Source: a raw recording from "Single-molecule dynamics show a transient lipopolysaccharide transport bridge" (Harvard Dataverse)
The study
The authors label one subunit of the machine at a time (LptA, B, C, D or E) and film single molecules in bacteria, inferred to be live Escherichia coli. These proteins carry LPS from the inner to the outer membrane. Fast recordings serve tracking; slower ones serve spot lifetimes. Other recordings alter LptC or inhibit LpxC.

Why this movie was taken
It is one of many lifetime recordings, collected to measure how long spots persist. Cells are untreated and no stimulus is recorded. Grey spots are fluorescently labelled LptC, the inner-membrane-anchored subunit; tag and dye are unknown. Single panel, TIRF, so only the cell side next to the coverslip is lit; cell outlines are not shown. 150 frames, 0.50 s apart, 0 to 74.8 s, from the start of a 200 s recording. A spot-rich 30.7 µm square crop, 0.080 µm per pixel, smoothed and background-subtracted, with fixed contrast and no bleach or drift correction. Spots are diffraction-limited; they can also vanish by bleaching, blinking or leaving the lit zone, and some may be dye stuck to the glass.

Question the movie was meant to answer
How long do individual LptC spots remain visible, and do they stay in place or move?

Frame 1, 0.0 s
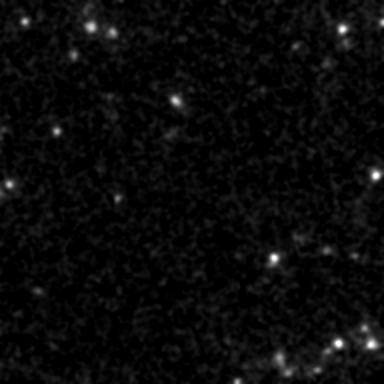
Gram-negative bacteria such as E. coli move LPS from its site of synthesis to the cell surface through the Lpt machine. In work elsewhere, LptB2FG uses ATP to pull LPS out of the inner membrane and pass it to LptC, whose single transmembrane helix sits in a side gate of the transporter, between one helix of LptG and one of LptF [PMC6744409], and whose periplasmic domain hands LPS on to LptA. LptA forms a bridge to LptD and LptE, which insert LPS into the outer membrane. LptC therefore sits where the motor meets the bridge. LptC in a completed bridge should be nearly immobile, tethered to a slowly moving outer-membrane protein, whereas unbridged LptC should diffuse in the inner membrane. Spot persistence may thus report how long bridges last, limited by dye survival and departure from the lit zone.

Labelled LptC is sparse, with roughly thirty spots resolved. Several are compact and bright, as expected for molecules that barely moved during the exposure. Fainter, smeared ones may be mobile, out of focus or partly bleached. Unequal brightness could also mean two copies lie too close to separate. Some neighbours lie only 1 to 2 µm apart, so they could share a cell, but the densest group spans about 10 µm and probably covers several. One frame cannot separate bridged LptC from slow or glass-stuck label.

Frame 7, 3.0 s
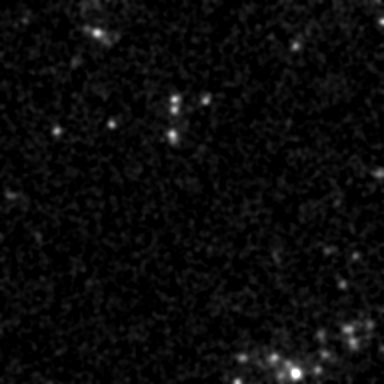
LptC behaves as a mixed population, with some molecules held in place and others roaming the inner membrane. Most isolated copies keep their positions throughout these 3 s, as expected if a bridge tethers them, although dye stuck to the glass would look the same. Two isolated ones do not last: one in the left half is lost within a single frame at 2.5 s, and one in the upper-left corner falls to a dim residue over the same second. Neither moves or smears first, which is how bleaching should look. In the crowded group the pattern reshuffles at nearly every frame, and near one edge a compact spot smears within 0.5 s, fitting unbridged LptC diffusing along a cell. Compactness in one frame was therefore a poorer guide to tethering than the first note implied.

About 4 µm from one of the steady molecules, a smeared signal wandering within about 1 µm becomes a compact spot by 2.5 s. This could be LptC being captured into a complex, but a pause or a different molecule is equally possible. In the upper middle another stationary spot simply appears, also at 2.5 s, with no smear before it.

Another bright site, briefly resolved into two copies about 0.7 µm apart, lasts to 2.5 s and is almost gone by 3.0 s. Bleaching, blinking or release could each explain that loss.

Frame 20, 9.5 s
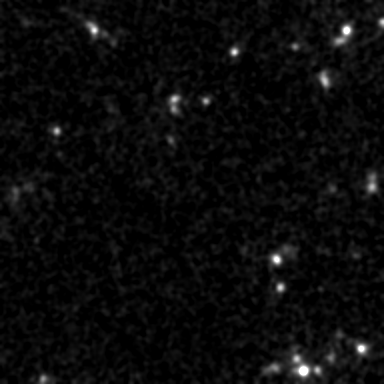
LptC divides more clearly into held and roaming copies, but some holds are short. At least five copies, including a dim, weakening one, recur in place through 9.5 s, so any bridges they occupy probably outlast this interval; dye stuck to glass remains possible. Among three aligned copies spanning about 3 µm, a streak runs between the held positions at 8.5 s, probably a mobile LptC passing them in the same cell, and the end copy is weaker by 9.5 s.

Elsewhere, diffuse signal gives way to a compact molecule that stays put from 5.0 to 7.5 s, is only a weak trace at 8.0 and 8.5 s and reappears elongated nearby at 9.5 s. That fits brief capture and release, though different molecules could share the site. A copy compact at 3.0 s likewise smears by 4.0 s, so brief compactness is weak evidence of stable bridging.

New bright copies probably diffuse around the cell into the lit zone or recover from blinking; new synthesis need not be invoked.

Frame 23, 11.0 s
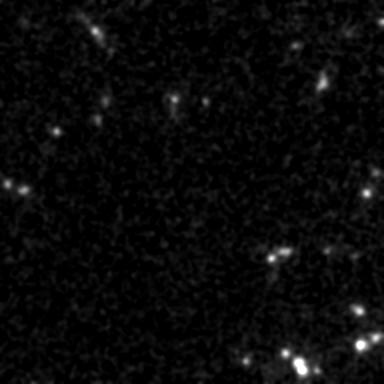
Some LptC copies leave their holds, and others drift too far to be stably bridged. The well-isolated copy in the upper half of the field is compact at 9.5 s, elongates, dims and is absent by 11.0 s, while faint signal briefly appears 2 to 3 µm away. Single-dye bleaching should be abrupt, so release into the inner membrane is plausible, but blinking or movement out of the lit zone could also explain it. A second bright copy, about 9 µm away and so in a different cell, gives way to faint, diffuse signal between 10.0 and 10.5 s.

In the central pair, one molecule moves about 1 µm by 10.5 s before leaving only a weak smear, while its partner shifts about 0.4 µm. These unequal movements argue against whole-cell drift and suggest slow diffusion, perhaps of LptC bound to LptB2FG without a bridge.

Another copy is stretched along one line at 9.5 and 11.0 s but compact at 10.5 s, probably roaming a cell's long axis. Several dim and bright copies still hold position, so bridging remains possible there, as does glass-stuck dye.

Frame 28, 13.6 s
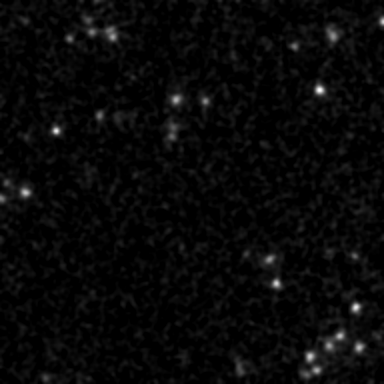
LptC keeps switching between short holds and roaming, even among copies close enough to share a cell. Below the roaming pair in the lower half of the field, faint signal at 11.0 s becomes a compact copy that stays within about 0.2 µm from 11.5 to 13.6 s, while its neighbours blur and shift. One LptC has probably joined a less mobile complex, though not necessarily a finished bridge. In the upper centre, a copy beside a steady molecule rests until about 12.6 s, then moves roughly 1 µm away, fitting release.

The brightest site at the lower right probably held several copies: it stays intense through 13.1 s, then drops within 0.5 s to ordinary brightness. New spots 2 to 3 µm away could be dispersing copies or unrelated arrivals.

Just above it, a copy vanishes from 12.0 to 13.1 s and reappears almost in place. Blinking or rebinding would explain this, so disappearance alone cannot mark a bridge breaking.

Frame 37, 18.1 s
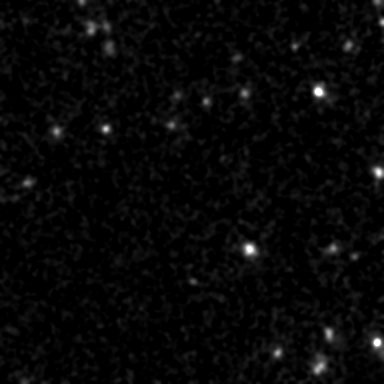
LptC holds end at very different times. The copy below the roaming pair, captured by 11.5 s, stays through 15.1 s, shifts about 0.5 µm, leaves a faint trace at 16.1 s and is gone at 16.6 s, so it was held for roughly 4 s. Just above, LptC signal is very bright and double at 16.1 s but a dim streak about 2 µm long 0.5 s later, so copies probably crossed paths, perhaps including the one just released, rather than forming a stable cluster.

Another mobile copy, left of centre in the upper half, settles by about 16 s and becomes compact by 17.1 s, fitting capture. In the upper centre, the bright copy at the top of the aligned group has kept its place since 0 s. It smears along the line of that group at 15.1 s before disappearing, so an LptC among roaming neighbours was held for at least 14.6 s and then probably released rather than bleached.

At least four copies have not moved, consistent with long-lived bridges or glass-stuck dye. One upper-right site fades at 14.6 s and is bright again in the same place by 17.6 to 18.1 s, so blinking, axial movement or replacement makes brightness an unreliable copy count, weakening my earlier several-copy reading.

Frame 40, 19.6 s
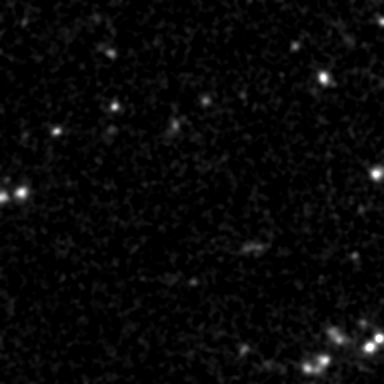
LptC leaves holds by at least two routes here: into free diffusion, or straight to another resting place. The bright copy near the centre stays compact at 18.6 s, elongates and weakens at 19.1 s, then is replaced by a faint streak about 2 µm long at 19.6 s. That sequence fits release better than bleaching. At the upper left, a compact copy likewise becomes a streak at 18.6 s, while its neighbour about 4 µm away does not move, which argues against field drift; a compact spot about 2 µm away at 19.6 s could be the same LptC recaptured.

The bright upper-right molecule shows two lobes at 18.6 s, then one spot about 1 µm from its old position through 19.6 s. One LptC hopping during the exposure could produce this, as could two copies. That move fits neither a stable bridge nor glass-stuck dye.

Several dim copies keep their places, one possibly blinking out at 19.1 s, so bridged or stuck molecules may persist.

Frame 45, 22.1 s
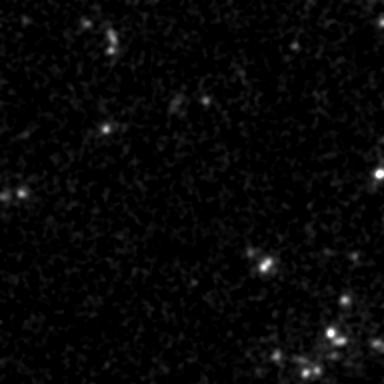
LptC keeps trading one resting place for another, and even a long hold can end within one or two frames. At the left, the copy held near a steady neighbour dims at 20.1 s as signal sharpens about 2 µm away, where a compact molecule stays until 22.1 s. Relocation and recapture fit, but faint signal was already there, so a second LptC is possible. That neighbour had kept the same place and nearly the same brightness since 0 s. At 21.1 s it breaks into weak, aligned signal reaching more than 2 µm from its site, and is then gone, favouring release over bleaching. An LptC held for at least 20.6 s and then freed to spread along a cell is the best candidate so far for a lasting hold that was not glass-stuck dye.

At the upper right, two compact spots about 1.2 µm apart at 20.1 s give way to the lower one alone, which blurs by 21.6 s and vanishes. One LptC shuttling between sites, or two fixed copies blinking in turn, could explain this, so my earlier exclusion of bridging there was too strong.

Right of centre, diffuse signal turns compact at 21.1 s but shifts over 1 µm within each following frame, so it is paused, not tethered. Several dim copies remain in place.

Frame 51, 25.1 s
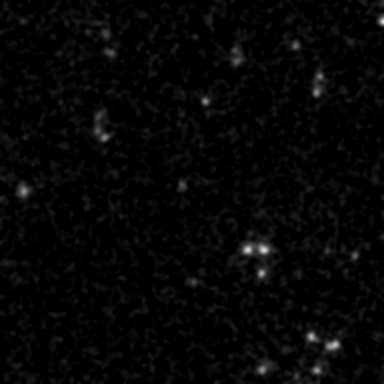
LptC seems to return repeatedly to some sites while neighbouring copies roam. Beside the central pair, a dim signal strengthens by 23.6 s, almost disappears at 24.6 s and is bright again at 25.1 s, always within about 0.3 µm. Blinking of one held copy fits best; exchange at a fixed complex is possible, so a gap in signal need not end a hold. The pair itself stays close through 23.1 s, then looks mostly single, and at 25.1 s two compact spots lie almost 2 µm apart. One copy probably jumped away while the other moved only about 0.7 µm, which fits two loosely held molecules rather than a fixed cluster.

In the upper left, a compact copy holds until 23.6 s, then its site broadens next to a second bright copy; by 25.1 s only curved, smeared signal remains, favouring release. The bright right-edge copy dims unevenly and is gone by 25.1 s, its cause unresolved.

Near the centre of the field, a dim spot appears within one frame at 22.6 s and does not move. No LptC has roamed within about 1 µm of it, so no cell is traced there, and label landing on the glass or recovering from a dark state is at least as likely as a bridge. At least four other dim copies have not moved.

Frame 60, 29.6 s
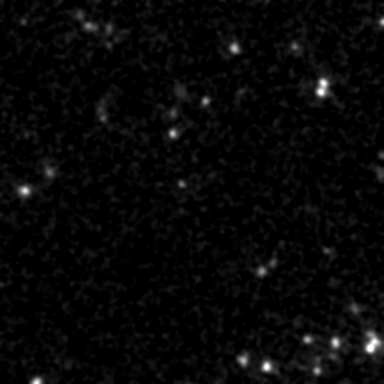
LptC copies keep returning to a few places, so a dark site does not mean its hold has ended. In the central group, the lower copy stays compact from 25.1 to 27.1 s, weakens at 28.1 s, is missing at 28.6 and 29.1 s and reappears within about 0.3 µm at 29.6 s. At 29.1 s the only clear signal lies about 2 µm away, where one of the pair had been at 25.1 s. One LptC hopping between two binding sites would explain this, as would two held copies blinking in turn. The left-hand copy likewise fades by 28.1 s and returns in place.

At the upper right, two compact spots about 0.8 µm apart are bright together at 29.6 s, which favours two nearby copies, though one hopping within the exposure remains possible.

At the lower right, copies reshuffle, then three nearly hold position from 29.1 to 29.6 s, too briefly to infer bridges. Two dim fixed copies are lost, one at 27.1 s after at least 26.6 s in place and one at 27.6 s after about 10 s. Each goes dark within a frame with no smear or shift, which favours bleaching over release. The other dim fixed copies remain, bridged or glass-stuck.

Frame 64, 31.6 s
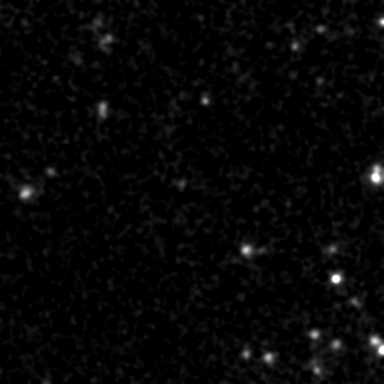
LptC seems to hop between nearby resting places rather than always leaving into open membrane. At the lower right, two sites about 2 µm apart share the signal at 29.6 s. The right one then dominates at 30.1 s, the left at 30.6 s and the right again at 31.1 s, before both are dimmer together at 31.6 s. This looks like exchange, but at 30.6 s a second bright copy also sits just over 1 µm from the right site, so two or more mobile copies sharing these stops fit at least as well as one LptC shuttling.

The roaming pair likewise gives way to three weaker lobes at 30.6 and 31.1 s, then mostly one compact spot about 2 µm from the earlier hold, fitting relocation and capture. Two lobes at the upper right vanish together within 0.5 s. Simultaneous bleaching of two copies is unlikely, so one hopping LptC now looks more plausible than my earlier two-copy reading.

A compact molecule appears at 31.1 s and brightens in place by 31.6 s, too briefly to imply a bridge. Several dim copies remain fixed, either bridged or glass-stuck.

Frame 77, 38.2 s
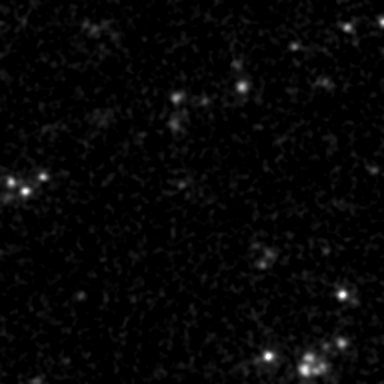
LptC holds continue to form and end within seconds, and copies can gather briefly without forming a stable cluster. The central roaming pair weakens to almost nothing by 35.1 s, then three compact, bright spots lie within about 2 µm at 36.1 s, and only weak signal remains at 37.1 s. One hopping LptC would share its light between stops, so this brighter burst favours several copies entering the lit zone and weakens my earlier single-molecule reading there.

To the right, a very bright copy stays put through 34.6 s and is gone at 35.1 s with no smear beside it. That abrupt end favours bleaching or blinking over slow release, though a fast exit is possible. A compact molecule about 2 µm away at 37.1 s shifts 1 µm by 38.2 s, so it is not stably bridged even if it is the same LptC. At the lower edge, one site is bright at 31.6, 35.1 and 38.2 s but dim or dark between, fitting blinking or repeated capture.

An upper-right copy holds from 33.6 to 37.1 s, then smears, suggesting release. Several dim copies stay fixed, bridged or glass-stuck.

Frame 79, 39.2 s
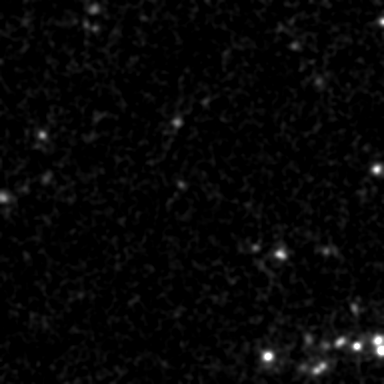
LptC copies disperse and are held again within a second, mostly over 1 to 2 µm. At the left, three compact copies at 38.2 s largely dissolve by 38.7 s. Three independent bleaching events in one frame are unlikely, so renewed roaming, perhaps of fewer molecules than spots, fits better. In the upper centre, one site dims as another 2 µm away strengthens and stays compact at 39.2 s, suggesting relocation. To its right, signal shifts between two sites about 1.5 µm apart, then both go dark together, again favouring one hopping LptC.

The bright lower-right copy fades over two frames, leaving a dim elongated spot about 1.4 µm away, which fits release. In the central group, diffuse signal becomes one bright copy that moves only about 0.2 µm, probably newly captured. A bright pair appears at the lower-right edge and stays, too briefly to imply bridging. The steady lower-edge copy and several dim ones hold position, either bridged or glass-stuck.

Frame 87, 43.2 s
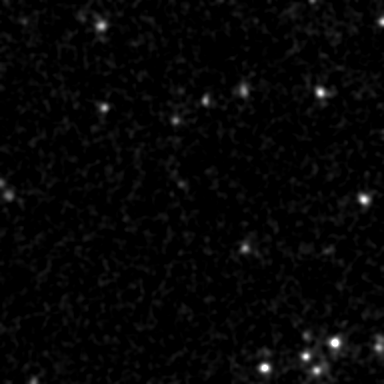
LptC completes what looks like a release-and-recapture cycle in the central group. The copy captured at 39.2 s elongates, and by 40.7 s two compact copies lie about 1.3 µm apart. One leaves only a faint curved signal at 41.2 s. The other stays compact to 42.2 s, smears at 42.7 s, and is compact again at 43.2 s about 2.3 µm away. The smear in between favours diffusion over blinking of two fixed copies.

At the lower edge, the copy I called steady is gone at 39.7 s, and a bright spot appears about 1 µm from its site at 43.2 s. If this is the same LptC, glass-stuck dye is ruled out there; bleaching plus a new arrival is also possible. The bright right-edge pair breaks up by 41.2 s, so it was no lasting assembly. Nearby, two copies about 1.4 µm apart hold from 40.7 to 43.2 s despite changing brightness.

In the upper right, a dim copy fixed since 0 s goes dark within one frame at 42.2 s, unmoved, as bleaching of bridged or glass-stuck label would look. The dim copy near the centre and a bright one at the upper-right edge stay fixed.

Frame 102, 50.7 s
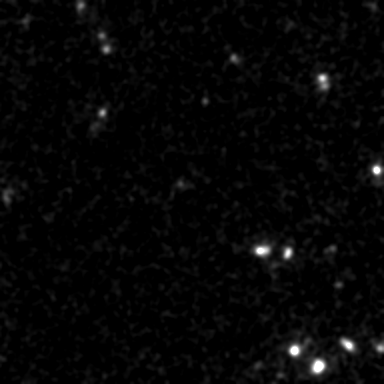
LptC in the central group is probably confined to one cell, where it alternates between roaming and pausing. The compact copy keeps nearly the same place until 44.2 s. At 44.7 s that site is dark and the signal lies about 2.2 µm away, and at 45.7 s a row of spots and streaks extends about 3.4 µm along one line through both places. Later stops lie on that line, and two bright copies sit about 2 µm apart on it at 50.7 s. Diffusion along an E. coli long axis fits this better than scattered label on glass, though identities are uncertain between stops.

Other holds last longer. The left-hand copy in the upper half shifts only about 0.4 µm over 7.5 s, while a second signal appears beside it at 48.2 s, so it could be bridged. At the right edge, LptC reappears about 2 µm away by 45.7 s, settles by 47.2 s, is missing at 47.7 and 48.2 s and returns in place, fitting blinking or recapture.

The fixed upper-right-edge copy, steady in place and brightness since 0 s, vanishes in one frame after 48.2 s without visible movement. Bleaching fits best, though fast release cannot be excluded. The dim copy near the centre persists.

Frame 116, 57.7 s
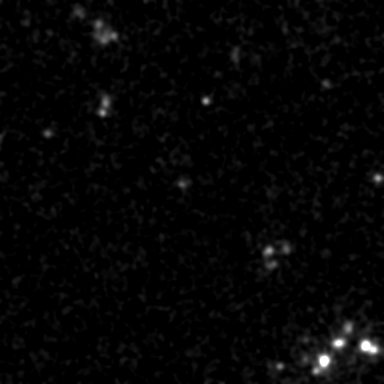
LptC separates into lasting and brief holds. Three copies keep their places for all 7 s: the left-hand upper one, the dim one near the centre and another dim one in the upper middle. This rules out field drift as the cause of movement elsewhere. The three are not equally good bridge candidates. Other LptC roams right beside the left-hand one, so it probably sits in a cell, whereas no signal has ever roamed within about 1 µm of the two dim ones, as expected of label on glass. By contrast, a copy about 2.5 µm from the upper-middle one holds from 53.2 to 54.2 s, splits into two lobes, spreads, and by 56.2 s is compact again about 1.5 µm along the same line, fitting brief capture, release and another pause. The right-edge copy shifts about 0.65 µm after 55.2 s, so it is probably not firmly bridged.

In the central group, LptC is almost dark at 56.7 s but forms three weak lobes at 57.7 s. Stops now also lie about 1 µm across the earlier line, so my one-cell, long-axis reading is weaker; a neighbouring cell may contribute.

At the lower right, a bright site holds from 53.2 to 55.2 s, intensifying in place, then shifts and looks double by 57.7 s, probably copies that met briefly.

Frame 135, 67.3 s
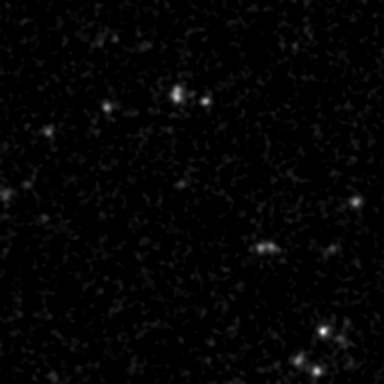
LptC is both held and roaming within the crowded lower-right group. Two sites about 1.5 µm apart stay occupied almost in place, one throughout this interval and the other from 59.7 s, both through 67.3 s, so bridging is possible there despite brightness changes. Meanwhile their bright neighbours rearrange over 1 to 3 µm and thin out by 67.3 s, through release, bleaching or departure from the lit zone.

At the right edge, LptC fills two stops about 2.5 µm apart at 62.2 s, then is mainly a short streak at the upper stop at 64.3 s and compact at the lower by 65.8 s. This fits shuttling within a cell, though more than one copy is involved.

The site beside the steady upper-middle molecule, vacated earlier, refills at 64.3 s, empties and refills within about 0.4 µm at 67.3 s, suggesting recapture or blinking. The central copy rests from 63.3 to 64.3 s, is dark at 65.3 and 66.3 s and returns two-lobed within about 1 µm, so it is not firmly bridged. The left-hand upper copy, in place since 45.7 s, gives way at 64.8 s to a spot about 0.5 µm off that then stays. Its hold of about 18 s therefore ended or its anchor moved, as glass-stuck dye would not. The two dim copies remain.

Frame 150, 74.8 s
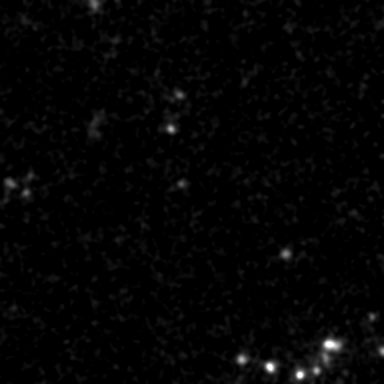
LptC holds thought lasting now end, leaving few candidates for stable bridges. In the upper left, one copy stays put to 70.3 s, shifts slightly and is gone by 71.8 s. Its neighbour vanishes by 69.3 s, returns within about 0.5 µm at 73.3 s, then gives way to a smear nearby. If that is the same LptC, it was not glass-stuck.

In the upper-middle pair, the right copy goes dark in a single frame at 68.8 s, at full brightness until then and without moving, so bleaching fits better than release. The left signal steps 1 to 2 µm along from its site, and two stops about 2.3 to 2.8 µm apart follow, with a streak between them at 73.3 s, fitting movement within one cell.

At the right edge, LptC brightens, drops sharply at 71.8 s, recovers nearly in place at 72.8 s and is gone by 73.8 s. Blinking or exchange of copies explains that recovery better than successive bleaching.

The dim central copy persists throughout. Of the two recurring lower-right sites, one empties at 68.8 s while the other stays lit amid reshuffling neighbours to 74.8 s, through one held copy, repeated capture or stuck label. Visible time therefore mixes binding, blinking and bleaching.

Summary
LptC links the LptB2FG motor to the LptA bridge that carries LPS to the outer membrane. Bridged LptC should be almost immobile, and unbridged LptC should roam the inner membrane. Both behaviours appeared from the first seconds and continued without an obvious change of state. Added up over the movie, the roaming copies trace rod-shaped areas, about 3 to 4 µm long where they stand apart, as expected of LptC confined to single E. coli cells. Within these, some copies were held for a few seconds: one settled by 11.5 s and was gone by 16.6 s, and another left its hold as a streak at 19.1 to 19.6 s. Others moved between stops 1 to 2.5 µm apart, notably at 42.2 to 43.2 s, when a smear separated two compact stops. A minority held longer beside roaming neighbours: from 0 to 14.6 s, from 0 to 20.6 s and from 45.7 to 64.3 s, the first two ending in a smear. The steadiest isolated spots, including the upper-middle one (2.5 to 68.3 s) and the dim central one (from 22.6 s to the end), lie where no LptC ever roamed nearby, so they are probably label on the glass. Spots in view fell from about 30 to about 18 per frame, probably mainly through bleaching, although new arrivals continued.

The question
The movie answers this partly. LptC both stays and moves: many holds last about 1 to 5 s, and a few in cell-like areas reach about 15 to 20 s. The longer-lived spots are mostly isolated and should not be read as bridges without cell outlines. Smearing before loss favours release in several cases, as at 15.1 and 21.1 s. Isolated spots instead went dark within one frame without moving, at 27.1, 42.2 and 68.8 s, as expected for bleaching. Spots also returned in place after gaps, as at 29.6 s. Visible time therefore mixes binding, blinking, bleaching and exchange. A true bridge lifetime needs tracking of all spots, exclusion of spots outside cells and a bleaching correction, and immobility alone does not prove bridging.

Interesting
The most persistent spots may not be in cells. In a companion LptC recording with cell outlines, compact spots that stay put also lie 1 to 3 µm from the nearest cell, and one shines for the full 122 s. That outline is a single earlier image, so small offsets are possible, but these distances are large. Counting such spots would lengthen an apparent bridge lifetime. I am fairly confident; cell outlines for this field and an unlabelled-protein, dye-only control would settle it.

One lower-right site is different: it lies within the crowded roaming area and stays lit in every frame for 75 s, with no loss of brightness, while brighter neighbours rearrange. This could be a stable bridge, repeated capture or stuck label. Its resistance to bleaching makes me cautious about a single dye. LptC also revisits one left-edge site, mostly between about 29 and 38 s, more than any other place in that area; this could be a docking complex or a blinking copy. Two-colour imaging with LptB or LptD, plus blinking controls, would test both.

Some LptC shifts 0.3 to 1 µm between frames, neither fixed nor freely smeared. It might be bound to LptB2FG without a bridge. This is tentative; fast tracking alongside labelled LptB, with LptA depleted, could separate the states.

